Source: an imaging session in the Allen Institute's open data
# During a looped film, many inhibitory cells near the surface of visual cortex go quiet

A mouse watched films for 76 minutes while 596 inhibitory neurons were recorded in its primary visual cortex. For the middle 27 minutes, one short film played over and over. Three quarters of the cells, taken together, kept about the same average activity. But 124 cells, most of them close to the brain's surface, fell to half their usual level, while 20 others more than doubled theirs. When the loop ended, the two sets swapped back.

This looks like a cortex growing used to a film, and that is probably not the main explanation. Most of the drop was there during the first showing. Running still drove the quietened cells strongly, though it did not restore their standing relative to the rest. The superficial cells seem to combine what is on the screen with the state of the animal. Deeper inhibitory cells follow the picture more closely.

## The circuit and the experiment

Cortical inhibitory neurons come in several families. Parvalbumin cells pool local excitation and inhibit the cell bodies of excitatory neurons. Somatostatin cells inhibit dendrites, and also inhibit other inhibitory cells. VIP cells, named for the peptide they make, mainly inhibit somatostatin cells. Neurogliaform cells, common in the outermost layer, spread slow inhibition over the tips of dendrites. VIP and neurogliaform cells are concentrated near the surface, where long-range feedback arrives. Which family is active therefore helps decide which inputs an excitatory neuron can respond to.

In this four-month-old female, inhibitory neurons of all families carried the calcium indicator jGCaMP8s. They could be watched together, but their families are unknown. A two-photon microscope sampled eight planes, each 400 µm across, about 11 times a second. Nominal depths ran from 66 to 284 µm, roughly layer 1 to the lower part of layer 2/3. Activity is given as ΔF/F, the fractional rise of fluorescence above a cell's baseline.

The mouse was head-fixed on a wheel and had no task. It saw 26 minutes of unrepeated footage, then an 81-second film 20 times, then 24 more minutes of unrepeated footage. It ran only 7% of the time. "Rest" below means at least 20 seconds after one run and 3 seconds before the next, and includes small fidgets. Film times allow for a two-second blank at the start of the session. The pictures themselves and the pupil were not available, and it is not known whether the mouse had seen these films on earlier days.

## A fifth of the cells go quiet during the loop

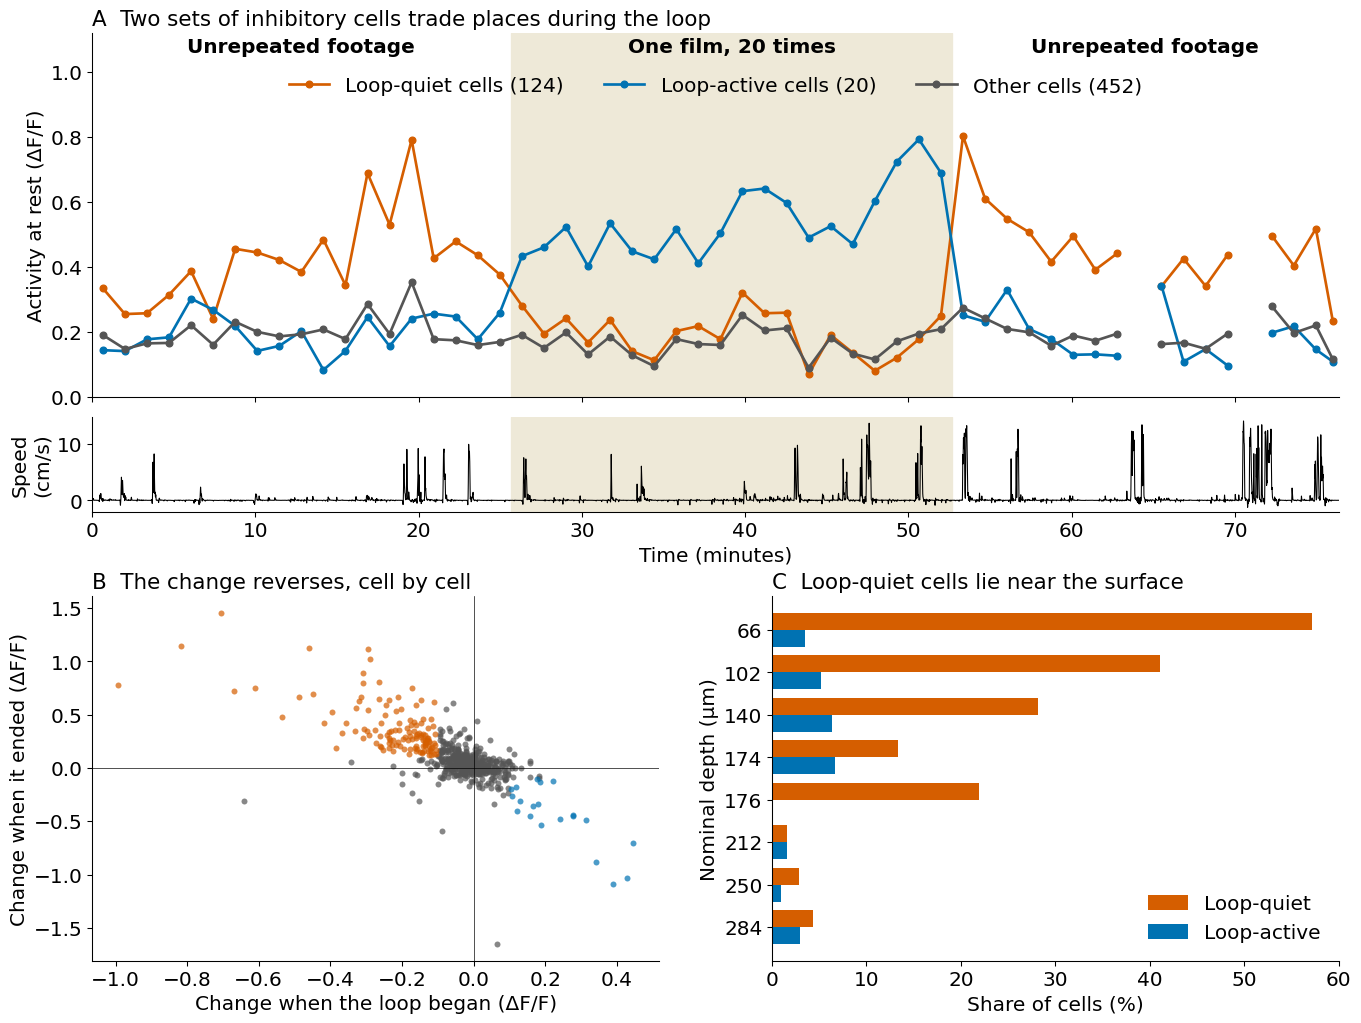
Cells that fell when the loop began tended to rise when it ended, and the reverse (correlation −0.73 across cells; panel B). I call a cell loop-quiet if its resting activity fell by more than 0.1 ΔF/F at the start and rose by more than 0.1 at the end. Loop-active cells did the opposite. These are the two ends of a continuum, without a sharp border.

The 124 loop-quiet cells, 21% of the total, averaged 0.43 during unrepeated footage and 0.20 during the loop. The 20 loop-active cells went from 0.19 to 0.54. The other 452 barely moved, from 0.19 to 0.17. The preferences held in stretches of the session that played no part in choosing the cells, for 122 of the 124 and 19 of the 20. Arbitrary pairs of time points usually yielded fewer than 15 loop-quiet cells, and at most about 50. They often yielded 20 apparently loop-active ones, so that small set rests on its consistency: as a group, it was more active in every showing than in any equally long stretch of unrepeated footage.

Depth strongly predicted which cells went quiet (panel C). They made up 57% of cells at 66 µm, 41% at 102 µm, 28% at 140 µm and only 3% below 200 µm. The gradient remained among cells with the clearest signals. Within a plane, they were scattered among their neighbours.

The typical cell slowly brightened or dimmed by about half over the session, probably because the focus drifted. Yet the switch appeared in both brightening and dimming cells. Among the steadiest cells, most of them deep, only 9% were loop-quiet, but the gradient held, at 30% above 150 µm and 2% below 200 µm. Nor did the switch come from the neuropil, the mesh of labelled fibres around each cell, which changed by only 1–3% and in the same direction around both sets.

Their position suggests that loop-quiet cells are largely VIP and neurogliaform cells. That is an inference from anatomy, which this recording cannot confirm.

## The switch comes too early to be mainly habituation

In trained mice, VIP cells are driven by novel images and suppressed by familiar ones (Garrett et al., 2020, eLife). If familiarity built up over the loop were the cause here, the cells should have treated the first showing like any other footage and then faded.

They did not wait. Loop-quiet cells averaged 0.45 in the seven minutes before the loop and 0.29 in the first 40 seconds of the first showing. In the same 40 seconds of later showings they averaged 0.24. About three quarters of the drop was thus present before anything had repeated that day. Loop-active cells had also already risen in those first 40 seconds, from 0.24 to 0.44.

The switch then deepened modestly. Loop-quiet cells fell short of the level expected from the other cells' activity by 0.16 in the first five showings and 0.23 in the last five. Loop-active cells climbed from 0.47 to 0.66, and dropped back to their old level once the loop ended. Drift could account for about half of these slow changes, and the remainder may be a real effect of repetition.

The simplest explanation for the immediate change is that the looped film differed in some visual property, such as contrast, motion or the size of its features. VIP and somatostatin cells have complementary tuning, with VIP cells preferring low contrast (Millman et al., 2020, eLife). A film rich in strong stimuli could tip the balance at once. Familiarity from an earlier day could do the same.

When the loop ended, loop-quiet cells shot up within about three seconds and averaged 0.80 over the next 35 seconds. That is nearly their running level, although the mouse had not yet begun to run. The excess subsided over several minutes. It may have been a response to the broken routine, but it happened only once, and the cells reached almost the same level during ordinary footage 17 minutes into the session.

## Twenty cells stand apart from a population that moves together

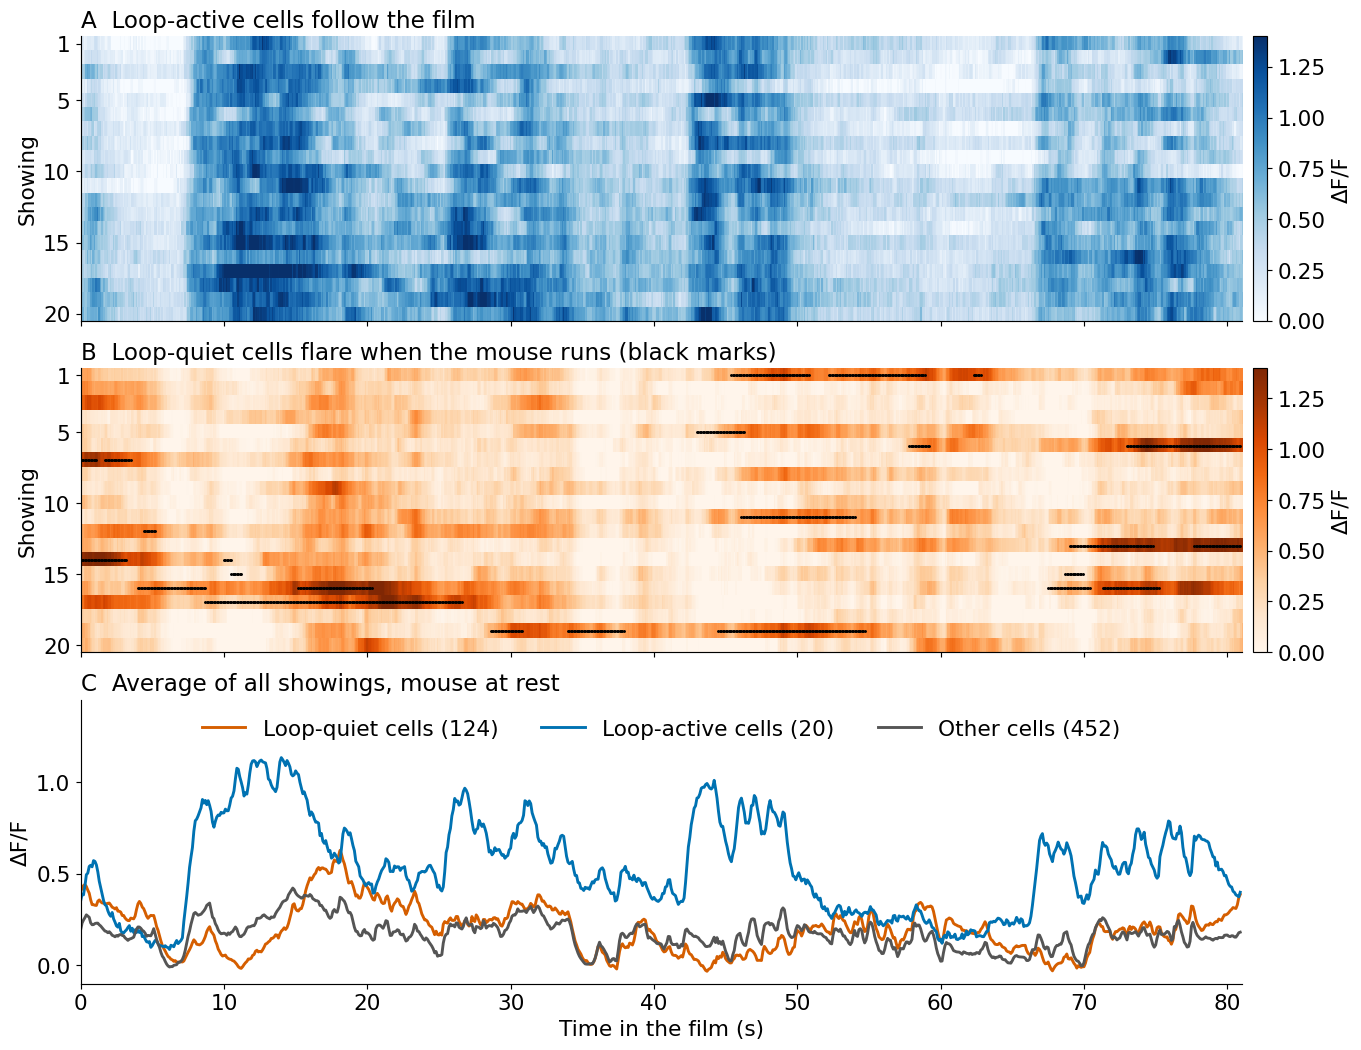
Most of these neurons rose and fell together. At rest during unrepeated footage, 93% of cell pairs were positively correlated, with a median of 0.18. Distance hardly mattered: the figure was 0.20 for cells within 50 µm of each other across the cortical surface and 0.17 beyond 300 µm. Loop-quiet cells were especially close partners, at 0.36. Between a loop-quiet and a loop-active cell, the median was only 0.02.

Loop-active cells were unusually faithful to the picture. They switched on at about 7, 26, 42 and 67 seconds into the film and stayed on for several seconds (panel A). Their correlation from one showing to another was 0.50, against 0.26 for the typical cell. Only 7 of the 20 were significantly excited by running.

While they were on, loop-quiet cells failed to rise with the rest of the population (panel C). Between the moments of weakest and strongest loop-active firing, the other cells more than doubled their activity, from 0.10 to 0.24. Loop-quiet cells stayed flat, at 0.19 and 0.18.

The same relation held outside the loop. During unrepeated footage, loop-quiet cells behaved like an amplified copy of the majority, minus a share of the loop-active cells' activity. Carried over to the loop, that rule predicts a fall from 0.43 to 0.26, about three quarters of the real fall to 0.20. The majority alone predicts a fall only to 0.39, and adding 20 of its cells at random does no better. The 27-minute switch may therefore be a prolonged version of something the circuit does from second to second.

My guess is that many loop-active cells are somatostatin cells acting as a brake. Somatostatin cells inhibit VIP cells, and in auditory cortex they tightly control the sensory responses of layer 1 neurons (Abs et al., 2018, Neuron). Against this, the two sets were never outright opposites. Their group averages were nearly uncorrelated, and their departures from the usual film response were weakly positively correlated (0.15). Two sets of cells receiving different mixtures of visual and arousal input could behave this way without inhibiting each other.

## Running lifts the quiet cells without undoing the switch

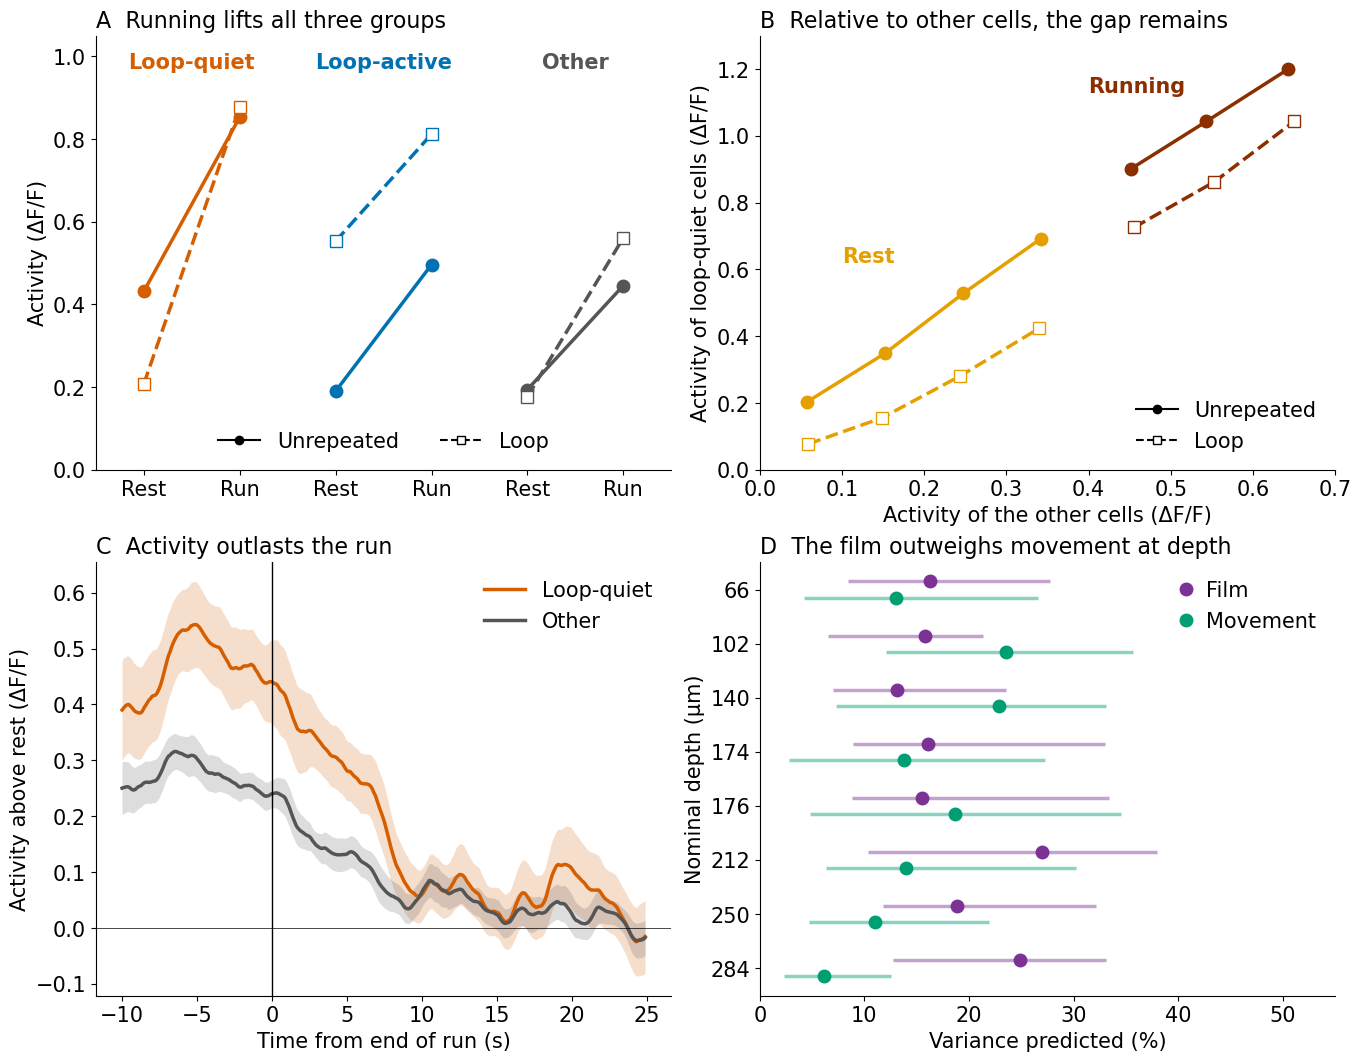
Running excited 511 cells (86%) and suppressed only 12. Mean activity rose from 0.22 to 0.56. This agrees with the finding that running recruits VIP, somatostatin and parvalbumin cells alike during visual stimulation (Pakan et al., 2016, eLife).

Loop-quiet cells had lost none of their capacity to respond (panel A). During running they reached 0.88 in the loop and 0.85 outside it. But the majority was more active in the loop's runs than in the others, at 0.56 against 0.45, and loop-quiet cells normally amplify such a rise. At moments when the majority was equally active, they were 0.18 lower in the loop during running, much like the 0.20 at rest (panel B). Loop-active cells also kept their preference while the mouse ran, at 0.81 against 0.50. Running thus seems to add excitation on top of the switch, leaving the presumed brake on. The comparison rests on about two dozen runs, a third of them in the loop.

Because these cells are so sensitive to the animal's state, a plainer possibility is that the resting mouse was simply drowsier during the loop. Its behaviour gives no sign of that. It began 3.8 movements a minute before the loop, 4.1 during it and 4.0 afterwards. Sensitivity to running was also not enough to make a cell go quiet. Among cells strongly excited by running, about half of those above 150 µm were loop-quiet, against a few percent of those below 200 µm. A change in overall arousal fits poorly, though an arousal signal aimed at the superficial layers remains possible.

The excitation outlasted each run (panel C, with standard errors shaded). Over 21 runs, it took about 7 seconds to halve in loop-quiet cells and about 6 in the majority, estimates too loose to tell apart. Ten seconds after the run ended, a quarter or less remained. The indicator is not that slow, since responses to brief movements were gone within two seconds. The mouse fidgeted about four times as much as usual after a run, but the cells stayed raised in still moments too. Lingering acetylcholine or noradrenaline is a plausible cause, as the axons releasing them track arousal and movement across the cortex (Collins et al., 2023, eLife).

## Deeper cells follow the picture more than the animal

The balance between vision and movement shifted over less than 200 µm of cortex (panel D above, showing medians and the middle half of cells). At 102–140 µm, the film predicted 14% of the typical cell's variance on held-out showings, and wheel movement predicted 23%. Below 200 µm the order reversed, to 23% for the film and 10% for movement. At 284 µm, the film was the better predictor for three quarters of cells.

The gradient did not continue to the surface. At 66 µm, movement predicted only 13% and the film 16%, even though this plane held the largest share of loop-quiet cells. Sensitivity to the kind of footage and sensitivity to running are thus partly separate properties.

The probable cause is a changing mixture of cell types. Inhibitory subtypes that fire most during arousal send more of their axon into layer 1, while putative parvalbumin basket cells sit at the opposite end of that range (Bugeon et al., 2022, Nature). Deeper cells also lie closer to the visual input rising from layer 4.

## A twitch of a few millimetres recruits most of the network

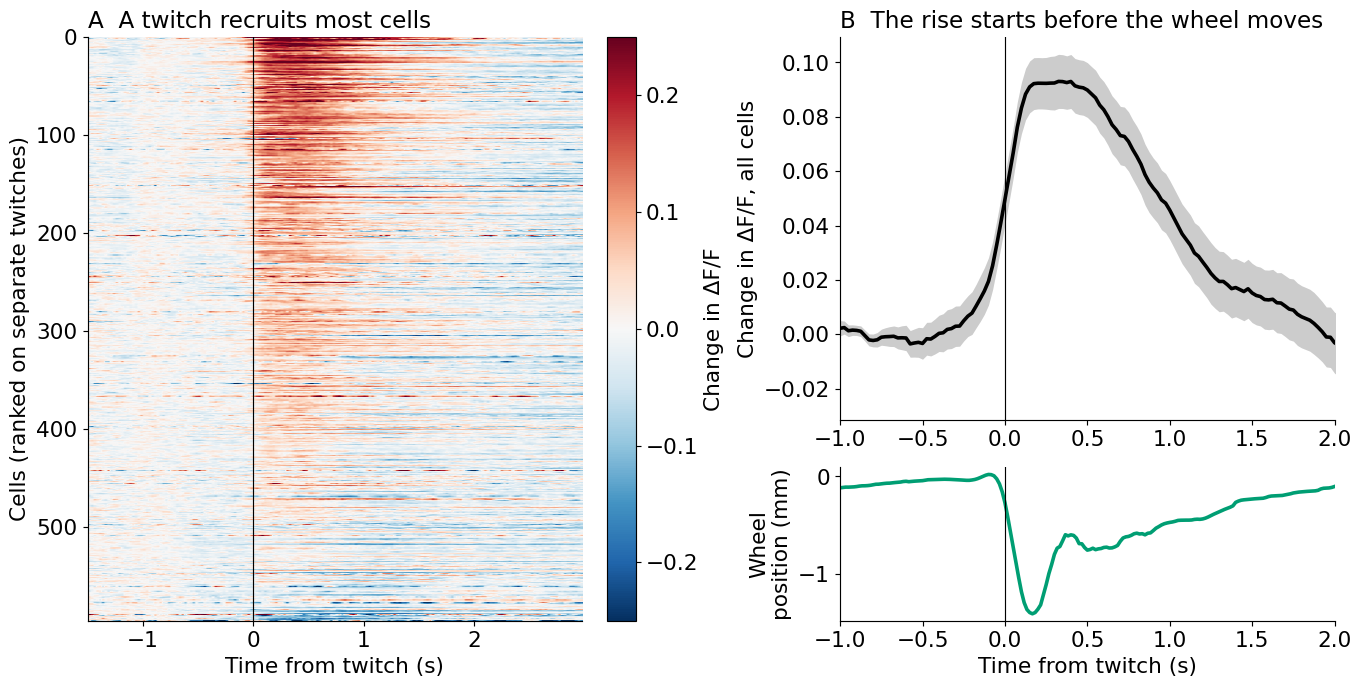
The mouse fidgeted far more often than it ran. Of 300 movements that followed at least four seconds of stillness, fewer than one in ten became runs. Another 136 were twitches lasting a second or less. These moved the wheel through a median of 2.6 mm, and 88% began with a small backward jerk.

A twitch was enough to excite 425 cells (71%), and it suppressed only 7. The population rose by 0.09 ΔF/F, over a quarter of the effect of running. The rise began about a tenth of a second before the wheel moved, a lead of only one imaging frame, and was half complete when movement started. It fell by half within a second. Bodily movement may well have begun before the wheel registered it, so the cells need not be anticipating anything.

Twitches reached the layers more evenly than runs did. Running raised cells above 150 µm by 0.45 and cells below 200 µm by only 0.21, whereas a twitch raised both by 0.09. Loop-quiet cells, for all their strong response to running, rose by an unremarkable 0.07.

A jolt of the focal plane is an unlikely cause. It should push cells that were drifting into and out of focus in opposite directions, yet both kinds brightened. The neuropil brightened too, but about 350 cells still responded with all of its signal subtracted. The response also survived subtraction of each cell's usual response to the film.

Fidgets are known to affect neurons across visual areas and layers (Ramadan et al., 2022, eNeuro). Here, movement seems to reach inhibitory cells in two forms: a fast, widespread pulse at onset, and a sustained drive weighted towards the upper layers. The pulse could be a copy of a motor command, a burst of acetylcholine, or the visual result of an accompanying eye movement.

## The film's signature is precise and barely wears out

Beneath these shared swings, 589 of the 596 cells followed the repeated film more consistently than chance. The pattern across cells identified which of the film's 81 seconds was playing 96% of the time on held-out showings, and 93% of the time during running. Twenty randomly chosen cells managed 57%. The population average alone managed 3%, so the information lies in the differences between cells. The surrounding neuropil also scored 93%, but removing its contribution only lowered the typical cell's consistency from 0.26 to 0.25.

Preferences changed little. A cell's average response to the first ten showings correlated at a median of 0.75 with its response to the last ten, close to the 0.81 between alternate showings. Patterns from the first five showings identified the moment in the film more than 80% of the time in both the next five and the last five. The typical response in the last five showings was 98% of its size in the first five. Even in loop-active cells, the slow climb raised troughs as much as peaks and left the size of their swings unchanged.

Over shorter times the response was transient. At the joins between segments of unrepeated footage, the population's estimated firing jumped by about 60% from the preceding second, to about 40% above its average. It peaked at 0.2 seconds and was back near its former level within a second. No reliable further decline followed over the next 15 seconds. This is what one would expect of cells that pool stable input from local excitatory neurons, which respond most strongly when the picture changes.

## What this suggests

In this one mouse, inhibitory cells carried a stable, detailed record of the film, a brief pulse at the start of movement, and a slower signal that depended on both the footage and running. The slower signal was concentrated in the top 150 µm.

If the proposed identities are right, visual input helps set which kind of inhibition prevails on the dendrites of excitatory cells, and running boosts the superficial kind without removing that bias. Excitatory cells were not recorded, so the consequence for them is conjecture. Looping a piece of the unrepeated footage would separate content from repetition. Identifying these same cells by their genes would show whether the 20 really are somatostatin cells.

